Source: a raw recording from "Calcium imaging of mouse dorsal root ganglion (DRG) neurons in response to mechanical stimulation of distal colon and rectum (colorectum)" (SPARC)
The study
Colorectum, spinal nerves and DRGs from T12 to S1 are kept alive ex vivo and still connected. The collection was made to characterise how colorectal sensory neurons respond to chemical stimuli and where they lie among the ganglia; distension and mucosal shear were applied first.

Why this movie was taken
It is one recording of many, not chosen for what it shows. It films the L5 ganglion of an 18-week-old male, zymosan group (not explained in the record). VGLUT2 sensory neurons express GCaMP6f, brighter when calcium rises. Only a small share of a ganglion's neurons serve the colon. The stimulus, read from the file name, is fluid flow along the colorectal lining; its onset is not recorded. Widefield, 175 frames, 0 to 34.8 s, one frame kept in 12, so brief events can be missed. Scale not recorded. Top: fluorescence as deposited, reduced in size. Bottom: the same field, aligned, showing each spot's rise over baseline relative to its surroundings (black none, white 7%), lightly smoothed. It hides field-wide changes; focus shifts, movement or drifting debris can light it up, and rings or crescents are probably dust on the optics.

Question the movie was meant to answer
Do any neurons in this ganglion change their calcium signal during the recording and, if so, which and when?

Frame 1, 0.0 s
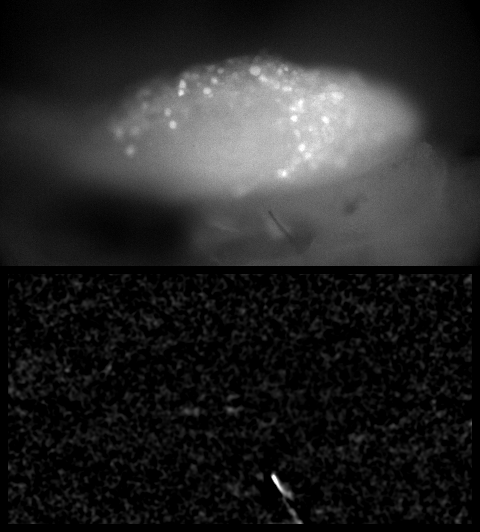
This L5 dorsal root ganglion holds the cell bodies of sensory neurons whose axons run from peripheral tissues to the spinal cord. Colorectal afferents are pseudounipolar: stretch or shear of the gut lining opens mechanically gated channels at their endings, and the resulting spikes travel along the spinal nerve toward the cord. Spikes that also invade the soma open voltage-gated calcium channels, and GCaMP6f reports the calcium entry with a fast rise and a decay over a second or so. Flow along the mucosa therefore tests whether any VGLUT2 neuron here serves the colon and senses shear. Few are expected to, since in mice most colorectal afferents lie in the thoracolumbar and lumbosacral ganglia on either side of L5.

The neurons appear to be at rest. Dozens of round somata glow along one margin and in a band across the ganglion, while the smoother middle is probably axon bundles and out-of-focus cells. Their unequal brightness mixes indicator level, resting calcium and depth, so a bright cell is not necessarily a firing one. No soma stands clearly above baseline in the rise map; two faint smudges in the middle match no distinct cell, and the strong streak follows a dark fibre outside the ganglion, so it reflects movement.

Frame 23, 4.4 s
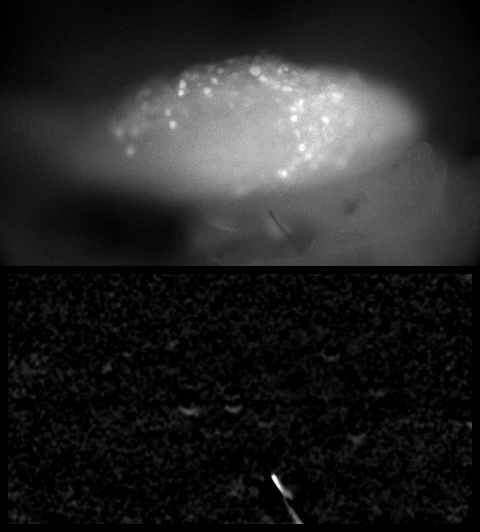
The L5 neurons remain quiet: no soma shows a sustained rise over these 4.4 s, and the bright cells along the margin and in the band keep about the same brightness. Either shear has not begun, or it is not driving enough somatic calcium entry in the visible cells to register. In DRG somata a single spike usually lifts GCaMP6f by more than 3% for a second or two (PMC6513768), so one in a clearly imaged cell should span several kept frames; weaker signals, or those of out-of-focus cells, could escape notice.

The two central smudges noted earlier have sharpened into fixed crescents that match no soma and hold nearly steady, so they are probably dust on the optics. A fainter crescent by the bright cell cluster has a similar shape and does not fill a cell body. The weak flicker along the ganglion's edge comes and goes along the boundary, which suggests slight tissue movement rather than neuronal firing.

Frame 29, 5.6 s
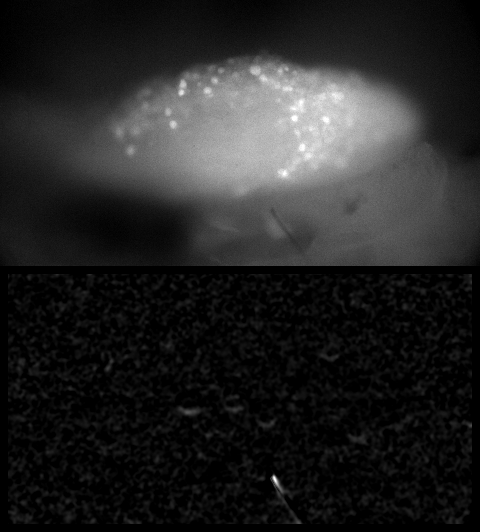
The L5 neurons still show no calcium response. No soma along the margin or in the band brightens as a filled, cell-sized spot, so any shear at the colorectal lining is not producing detectable somatic calcium entry in the visible cells. A sustained burst in a colorectal afferent would probably raise GCaMP6f across several consecutive frames; only weak signals, or those of poorly focused cells, should be missed.

What changes is mechanical. The ganglion shifts by less than a tenth of a cell diameter from 4.8 s, when the thin line along its edge returns briefly. At 5.6 s the dark fibre outside the ganglion slips sideways and its streak weakens abruptly. This small tissue displacement may come from bath flow or from tugging through the attached nerve, but alone it cannot be taken as the stimulus onset. Several crescents now share the same shape and orientation without matching somata, which strengthens the dust explanation, since fixed specks would leave such edges when the moving tissue is aligned.

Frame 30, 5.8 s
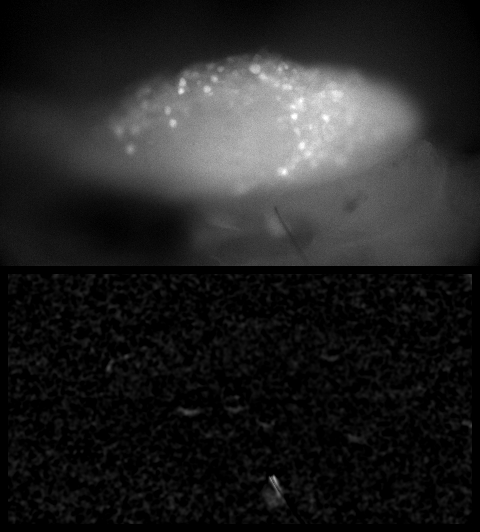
Shear probably begins now, and no L5 neuron answers at once. Within one kept frame, between 5.6 and 5.8 s, the ganglion dims by about 3% and the tissue beside it by nearly 9%. A loss spread over cells and surroundings alike is light falling away, not calcium leaving neurons. It is probably tied to the stimulus: a distension recording of this same ganglion dims in the same way four times, for about 5 s each, matching the four 5 s pressure steps this laboratory applies through computer-controlled valves (PMC6513768).

The ganglion shifts at the same moment by about a quarter of a cell diameter toward its cell-rich margin. Its somata move together and keep their relative brightness to within about 1%, and none fills in on the rise map; spike-driven calcium entry would brighten individual cells in place. The fibre outside the ganglion moves with them, its streak splits into parallel lines, and a diffuse patch appears beside it. Fluid entering the colorectum could tug the preparation through its nerve, although the tug itself is a guess.

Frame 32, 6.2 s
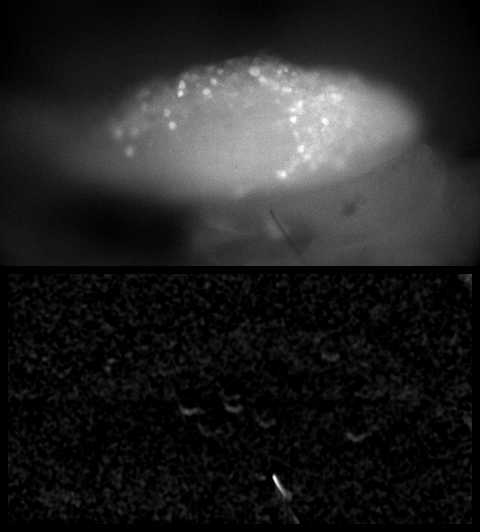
The L5 neurons show no calcium response in the first half second of probable shear. The somata along the margin and in the band keep their relative brightness, and none fills in on the rise map. The field stays dimmed, as it would if the flow that probably began at 5.8 s continues.

The ganglion rebounds. Between 5.8 and 6.0 s its somata swing back together by about a quarter of a cell diameter, the reverse of the previous jerk, and by 6.2 s they lie slightly beyond their starting position. An overshoot like this is expected when a sudden pull sets a flexible preparation rocking; spike-driven calcium entry would pick out individual cells instead. The dark fibre moves further than the somata and partly sideways, so its paired lines merge into one strong streak, which suggests a loosely held strand. The crescents sharpen together as the tissue moves, including the one beside the bright cell cluster, which further supports dust over responding neurons.

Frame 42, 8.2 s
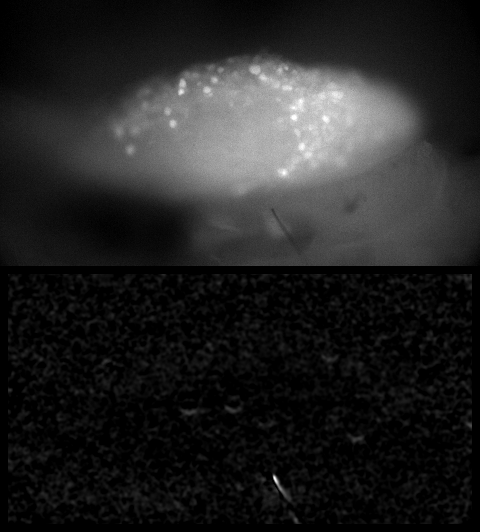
The L5 neurons still show no detectable calcium response. Somata along the margin and in the band keep their relative brightness to within about 1%, and none fills in on the rise map through 8.2 s. The field remains dimmed, so shear has probably been running for more than two seconds, long enough for sustained firing in a shear-sensitive afferent to build a visible GCaMP6f signal. A faint speck near one end of the ganglion fades into the flicker, and it lies just outside the tissue margin, where there is no distinct soma.

The ganglion keeps rocking back and forth, by up to a quarter of a cell diameter between kept frames, until about 7.2 s. The swings die down, and a slow one-way creep toward the cell-rich margin replaces them. Damped rocking followed by creep is what a sudden, then maintained, pull would produce, perhaps by flow in the attached gut. The crescents hold through most of the interval, then dim together by 8.2 s. Their shared fading fits fixed dust whose offset from the tissue is changing, rather than several neurons recovering at once.

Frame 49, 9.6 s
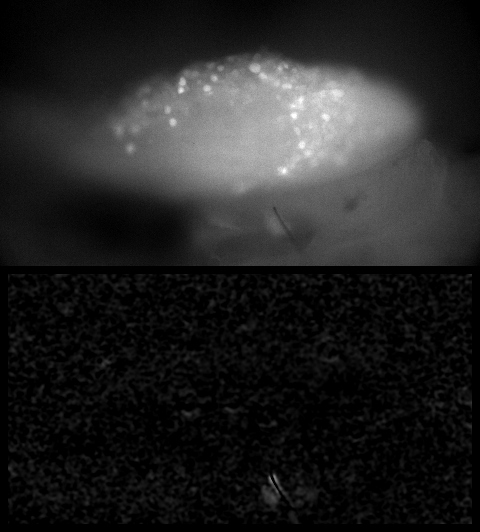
The L5 neurons still show no calcium response through 9.6 s, although the field stays dimmed and shear is probably running. The somata along the margin and in the band keep their relative brightness, and none fills in on the rise map. A faint, diffuse glow appears from about 8.8 s and is nearly gone by 9.6 s, but it lies just beyond the ganglion's blunt end, is broader than a soma and matches no cell. It is probably drifting material or shifting out-of-focus tissue.

The preparation creeps steadily toward the cell-rich margin: the somata move together by about a quarter of a cell diameter, while the dark fibre also moves sideways, so its streak splits into parallel lines by 8.8 s and the paler patch beside it returns. That configuration resembles the one at 5.8 s, which suggests a loose strand carried with the tissue. The crescents fade further over the same interval, again tracking displacement rather than calcium.

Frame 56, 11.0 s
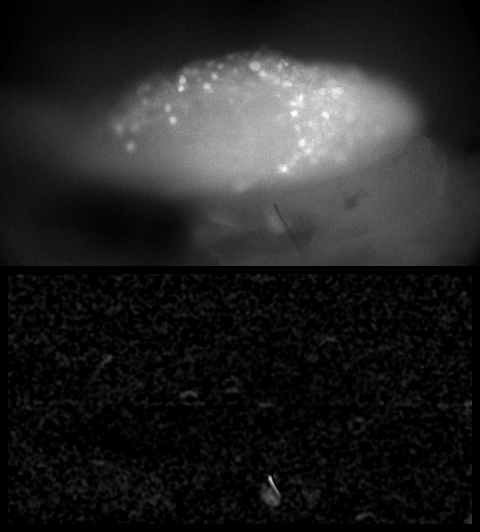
The L5 neurons still show no calcium response through 11.0 s. Somata along the margin and in the band keep their relative brightness, and none fills in on the rise map. Any shear so far has not produced detectable, sustained calcium entry in a visible cell body.

The ganglion is carried a further fraction of a cell diameter, its somata and the dark fibre moving in much the same direction. The crescents give the best evidence yet for dust: they fade by 10.0 s, then return from 10.4 s curving the opposite way and slightly displaced. Fixed specks would do this if the tissue passed through its baseline position and out the other side; a neuron filling with calcium would not. The thin streak strengthening near one end lies along the tissue margin and matches no soma, so it is probably the same displacement. A broad, faint glow beyond the ganglion waxes and wanes over a dark area without distinct cells, so it is not a neuronal signal.

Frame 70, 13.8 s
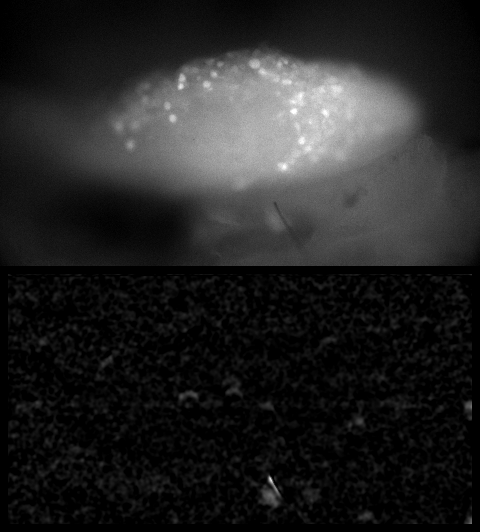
The L5 neurons still show no calcium response through 13.8 s. Somata along the margin and in the band keep their relative brightness to within about 2%, and none fills in and stays bright on the rise map. With the field still dimmed, shear has probably been running for eight seconds, which makes sustained, shear-driven firing in these visible cells less likely. Weak firing, or responses in cells out of focus, could still be missed.

The ganglion creeps on by a fraction of a cell diameter and is slowing, its somata moving together; it now lies most of a cell diameter from where it started. The central crescents keep their new curvature and strengthen gradually, as fixed dust would if the tissue moved further past its baseline position. Near the ganglion's lower margin, a faint ring becomes a more compact spot by 13.8 s. It is the most cell-like mark so far, but it was ring-shaped at 12.8 s and matches no distinct soma, so it is probably dust too. The margin streak fades and returns, and a weak speck lies beyond the tissue; neither marks a neuron.

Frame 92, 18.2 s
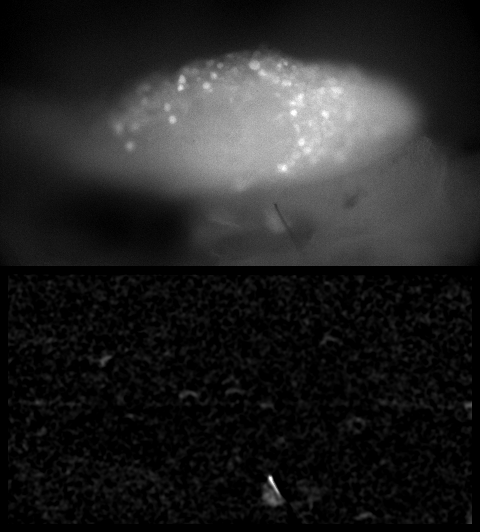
The L5 neurons still show no burst-like calcium response through 18.2 s. A few somata, including the brightest in the band and the one at its lower end, have gained about 2% on their surroundings since the field dimmed, but they did so together and now hold level. Loss of stray light, clipping of the brightest cells and displacement would all raise such cells; a shear-driven burst would rise and decay in one cell. If shear is still under way, few or none of these in-focus cells are colorectal afferents driven by it.

The lower-margin spot that looked most cell-like at 13.8 s opens back into a hollow ring by 16.8 s, as an out-of-focus dust speck would and a calcium-filled soma would not. The ganglion's creep stops at about 15 s and reverses from about 17 s, carrying the somata back by nearly a quarter of a cell diameter by 18.2 s. The streak at the opposite margin shortens into a brighter fleck during this reversal, from 17.4 s; it lies at the tissue edge with no distinct soma beneath it, so edge displacement or debris is more likely than firing.

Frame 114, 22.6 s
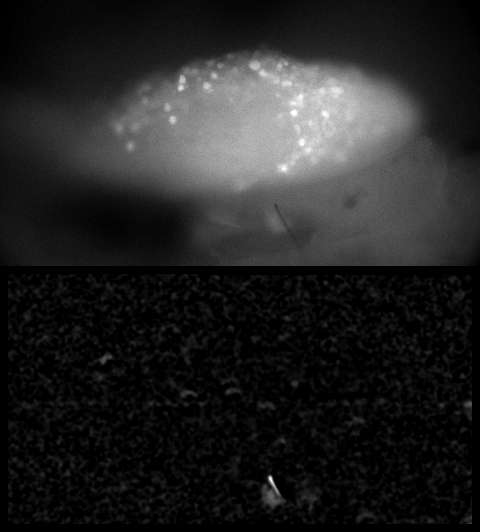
No neuron shows a convincing calcium response through 22.6 s. A faint, compact spot stands out on the rise map at 20.4 s and again at 22.6 s at a bright soma in the band, but this is not a new event: the cell has stayed about 2% above its surroundings since about 14 s, without a step or transient in this interval. The gain began when the field dimmed, and the cell's core is bright enough to clip in this recording, so less stray light would make it look relatively brighter. A similar speck at the bright soma at the band's lower end behaves in the same way. Weak firing in the band cell is not excluded, but nothing here requires it.

The preparation has nearly stopped moving: the somata drift by only about a tenth of a cell diameter, there and back. The central crescents and the fleck at the opposite margin persist with little change, as expected of a standing displacement rather than of GCaMP6f rising and decaying with bursts. The lower-margin ring weakens. The field stays dimmed, so shear is probably still running.

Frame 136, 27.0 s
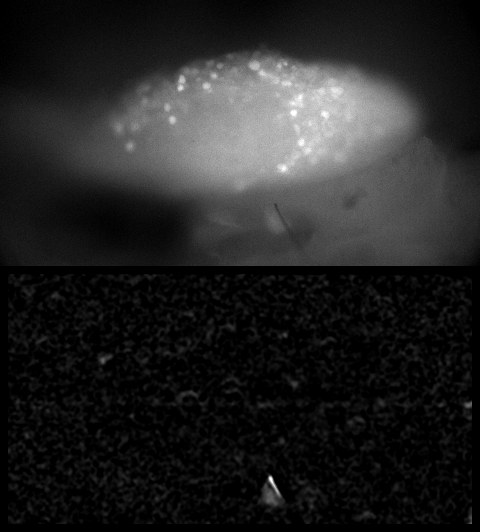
No neuron shows a convincing calcium response through 27.0 s, but one small soma at the ganglion's margin, one of a close pair, is brightening slowly. It gains about 1% on its surroundings during this interval, reaching about 2% by 27.0 s, and its speck on the rise map, clear from about 23 s, is still present then. That climb takes several seconds, far slower than a GCaMP6f burst. Spikes arriving faster than one every two seconds can sum into a slow rise (PMC6513768), but a gradual focus change is at least as likely.

The bright soma in the band stays level at about 2.5% and its mark becomes irregular by 27.0 s; the lower-end speck is level too. Neither grows, so stray-light loss and displacement remain the likelier causes. A diffuse patch over an out-of-focus bulge at the lower margin brightens by about 1.5% for half a second at 26 s, near the limit of detection.

The somata scarcely move, while the paler patch beside the loose fibre strengthens. The lower-margin ring returns and the central crescents open toward rings by 27.0 s, supporting out-of-focus dust. The field is still dimmed, so shear probably continues.

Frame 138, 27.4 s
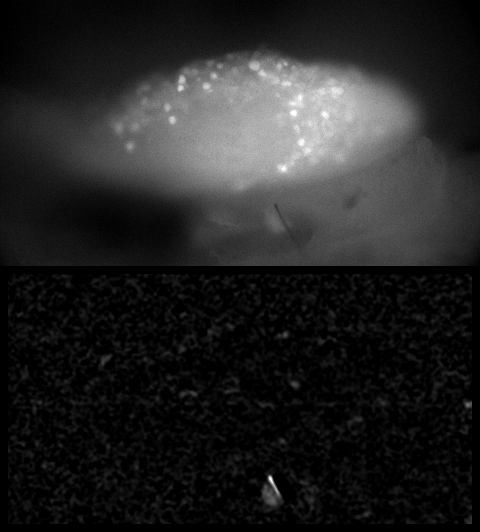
The L5 neurons still show no convincing calcium response at 27.4 s. The mark at the bright soma in the band persists and looks slightly rounder than at 27.0 s, but it does not grow and stays close to the flicker. Equally weak specks remain near bright cells at the margin and at the band's lower end. If one neuron were starting a burst, GCaMP6f should climb within these 0.4 s, so a small standing change in focus or position remains the likelier cause. Low-rate spiking in the band cell is still possible.

The somata hold position and relative brightness. The central crescents, the fleck at the opposite margin and the patch beside the loose fibre all dim somewhat together, while the fibre's streak remains strong. Such shared weakening in structures that are not cells suggests a slight mechanical or focus change, and gives no sign that shear has recruited an afferent here.

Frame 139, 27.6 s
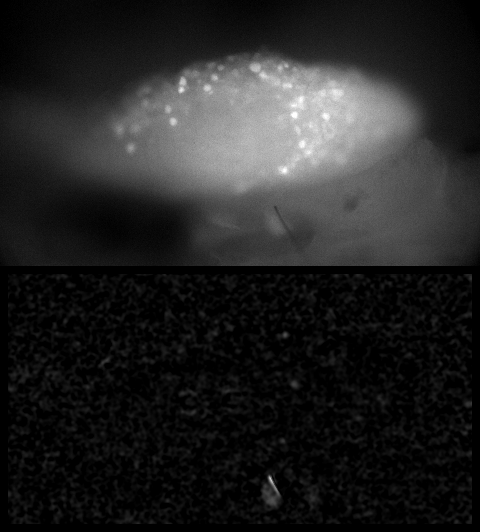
No L5 neuron shows a convincing calcium response at 27.6 s; the event is mechanical, and shear is probably ending. After several nearly still seconds, the ganglion jerks by roughly a quarter of a cell diameter within 0.2 s, back toward its starting position. The whole field begins to brighten in the same frame, reversing the dimming that began at 5.8 s, which would fit the flow switching off. Light returning to cells and surroundings alike is not calcium entry. The somata move together and keep their relative brightness, so a release of the earlier pull explains the jerk better than firing. The loose fibre travels with them, and its streak thins and begins to split.

The central crescents, the lower-margin ring and the fleck at the opposite margin fade, as position-dependent artefacts would. The faint marks at the bright band soma, the margin soma and the band's lower end persist almost unchanged in this frame. Because the rise map is smoothed over time, one frame cannot yet show whether they survive the change in light and position. None grows, which still argues against a burst.

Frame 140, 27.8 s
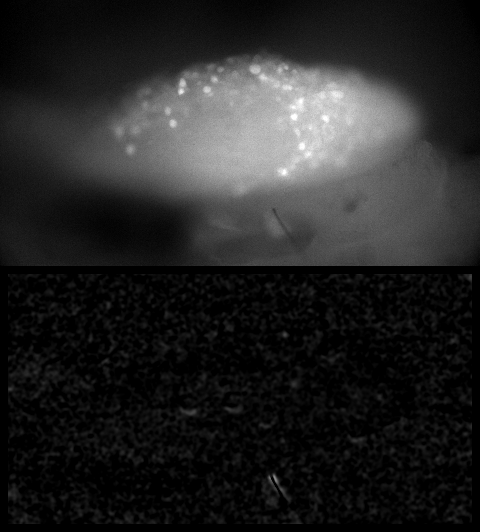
No L5 neuron starts a calcium response between 27.6 and 27.8 s; the whole preparation is springing back. The somata return together by another quarter or so of a cell diameter, leaving them only about a fifth of a cell diameter from their starting position, and the field regains the brightness it lost at 5.8 s. Together, light and position mark out about 22 s that were probably the period of shear. The loose fibre moves partly sideways, splitting its streak into two clear parallel lines.

Crescents return at the two central sites and fainter ones appear elsewhere, all curving the same way and filling no soma, as fixed dust would when the tissue moves. The marks at the band soma and the band's lower end weaken as the light returns, which ties most of their excess to light or position rather than calcium. The speck at the margin soma persists, so it alone is not explained by either change. Low-level firing there is possible, but a slow focus drift would also outlast the jerk.

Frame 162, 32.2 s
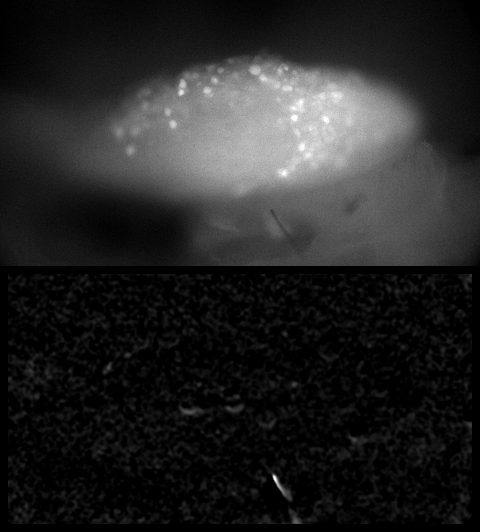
No L5 neuron shows a convincing calcium response through 32.2 s, and the preparation settles, probably with the flow now off. The rapid return is over by 28.0 s, leaving the somata about an eighth of a cell diameter from their starting position and drifting slowly closer. The loose fibre's paired lines merge into one strong streak that stays almost unchanged for over three seconds, which fits tissue at rest in a new position better than GCaMP6f rising and decaying with bursts.

The small margin soma stays about 2% above its early brightness for several seconds and then declines slightly, by about half a percent at most. Light and position are nearly back to their early values, so those cannot explain it. Slow, low-rate firing could, as could gradual focus drift; a burst during shear would have decayed within a second or two of its end. The mark at the bright band soma has fallen by more than half, comes and goes, and is compact again at 32.2 s without exceeding its earlier strength. The band's lower end is back to its early level. The crescents and a faint glow along the lower margin persist without filling any soma.

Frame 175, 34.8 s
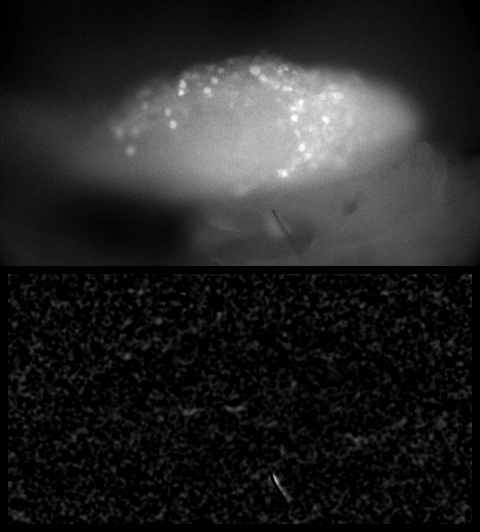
The L5 neurons finish the recording without a convincing calcium response. From 32.2 to 34.8 s the somata along the margin and in the band hold their position and relative brightness, and none fills in on the rise map. The bright band soma and the small margin soma end about 1 to 1.5% above their early levels, hardly clear of the grainier final map, and neither showed the climb and decay expected of a burst. The whole ganglion fades slowly by about 1% after the light returns, as bleaching might cause.

The loose fibre's streak and the central crescents weaken at the end, again without any cell responding.

Over nearly 35 s, then, the ganglion moved but no visible neuron reported shear, which probably ran from 5.8 to 27.6 s. That is the expected outcome at this level: of 791 mouse colorectal afferents mapped in L5 to S1, only seven lay in L5, and all were distension-sensitive rather than shear-sensitive (PMC6513768). Out-of-focus cells, clipped bright cells and spikes too weak to register prevent a firmer negative.

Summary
Colorectal afferents have mechanically gated endings in the gut wall and cell bodies in the DRGs. Spikes that invade a soma open calcium channels, and GCaMP6f reports the calcium entry. At 0.0 s dozens of VGLUT2 somata lay along one margin and in a band of this L5 ganglion, at unequal resting brightness. They kept their relative brightness to within about 3% until 34.8 s, and none showed the climb and decay expected of a burst.

The main change was mechanical and probably tied to the stimulus. At 5.8 s the field dimmed within one frame and the ganglion jerked, rocked until about 7.2 s, then crept most of a cell diameter toward its cell-rich margin by about 15 s. It partly returned at 17 to 19 s, held nearly still, and sprang back near its starting position at 27.6 to 28.0 s as the light recovered. Crescents reversed curvature with these shifts, as fixed dust would. The same ganglion's distension recording dims four times for about 5 s, like the laboratory's pressure steps (PMC6513768), so shear probably ran from 5.8 to 27.6 s.

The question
I saw no neuron with a convincing calcium change. Two weak candidates remain. The bright band soma stood about 2.5% above its surroundings at 25.4 to 27.4 s, but most of that came and went with the light and position, and its core clips in this recording. A small margin soma rose slowly by about 2% between about 20 and 27.4 s, outlasted the return of light, and ended about 1.5% up; slow focus drift explains it at least as well as low-rate firing.

The movie answers the question fairly well for the in-focus cells. A single spike usually gives more than 3% for a second or two (PMC6513768), and a rise of that size added to these cells' traces would nearly always stand out; rises of 1.5% often would not. It cannot exclude weak signals, or firing in clipped or out-of-focus cells. Silence fits earlier mapping, in which only seven of 791 lumbosacral colorectal afferents lay in L5 and none of those responded to shear (PMC6513768).

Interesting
1. The ganglion travels most of a cell diameter and returns as the light recovers. Flow filling the colorectum could pull it through the attached nerves. The movement is certain and its link to the stimulus likely; the mechanical path is a guess. Recording the valve signal, and repeating the flow through a bypass or with the nerve slackened and pinned, would test it.

2. The small margin soma's slow rise survived the change of light and position at 27.6 to 28.0 s. It could be low-rate spontaneous or shear-evoked firing, perhaps altered by zymosan treatment. It also gained about 1% during the distension recording, which suggests drift as readily as activity. My confidence is low. The full-rate trace should reveal fast rises if it spikes, and refocusing during a control run without flow would test drift.

3. Bright somata cluster in the margin and band, with a smoother middle. This probably reflects cell bodies around axon bundles, as in other DRGs, while brightness may reflect indicator level or resting calcium. I am fairly confident of the layout but not the cause. Optical sectioning, then ionomycin with high and zero calcium, would test both.

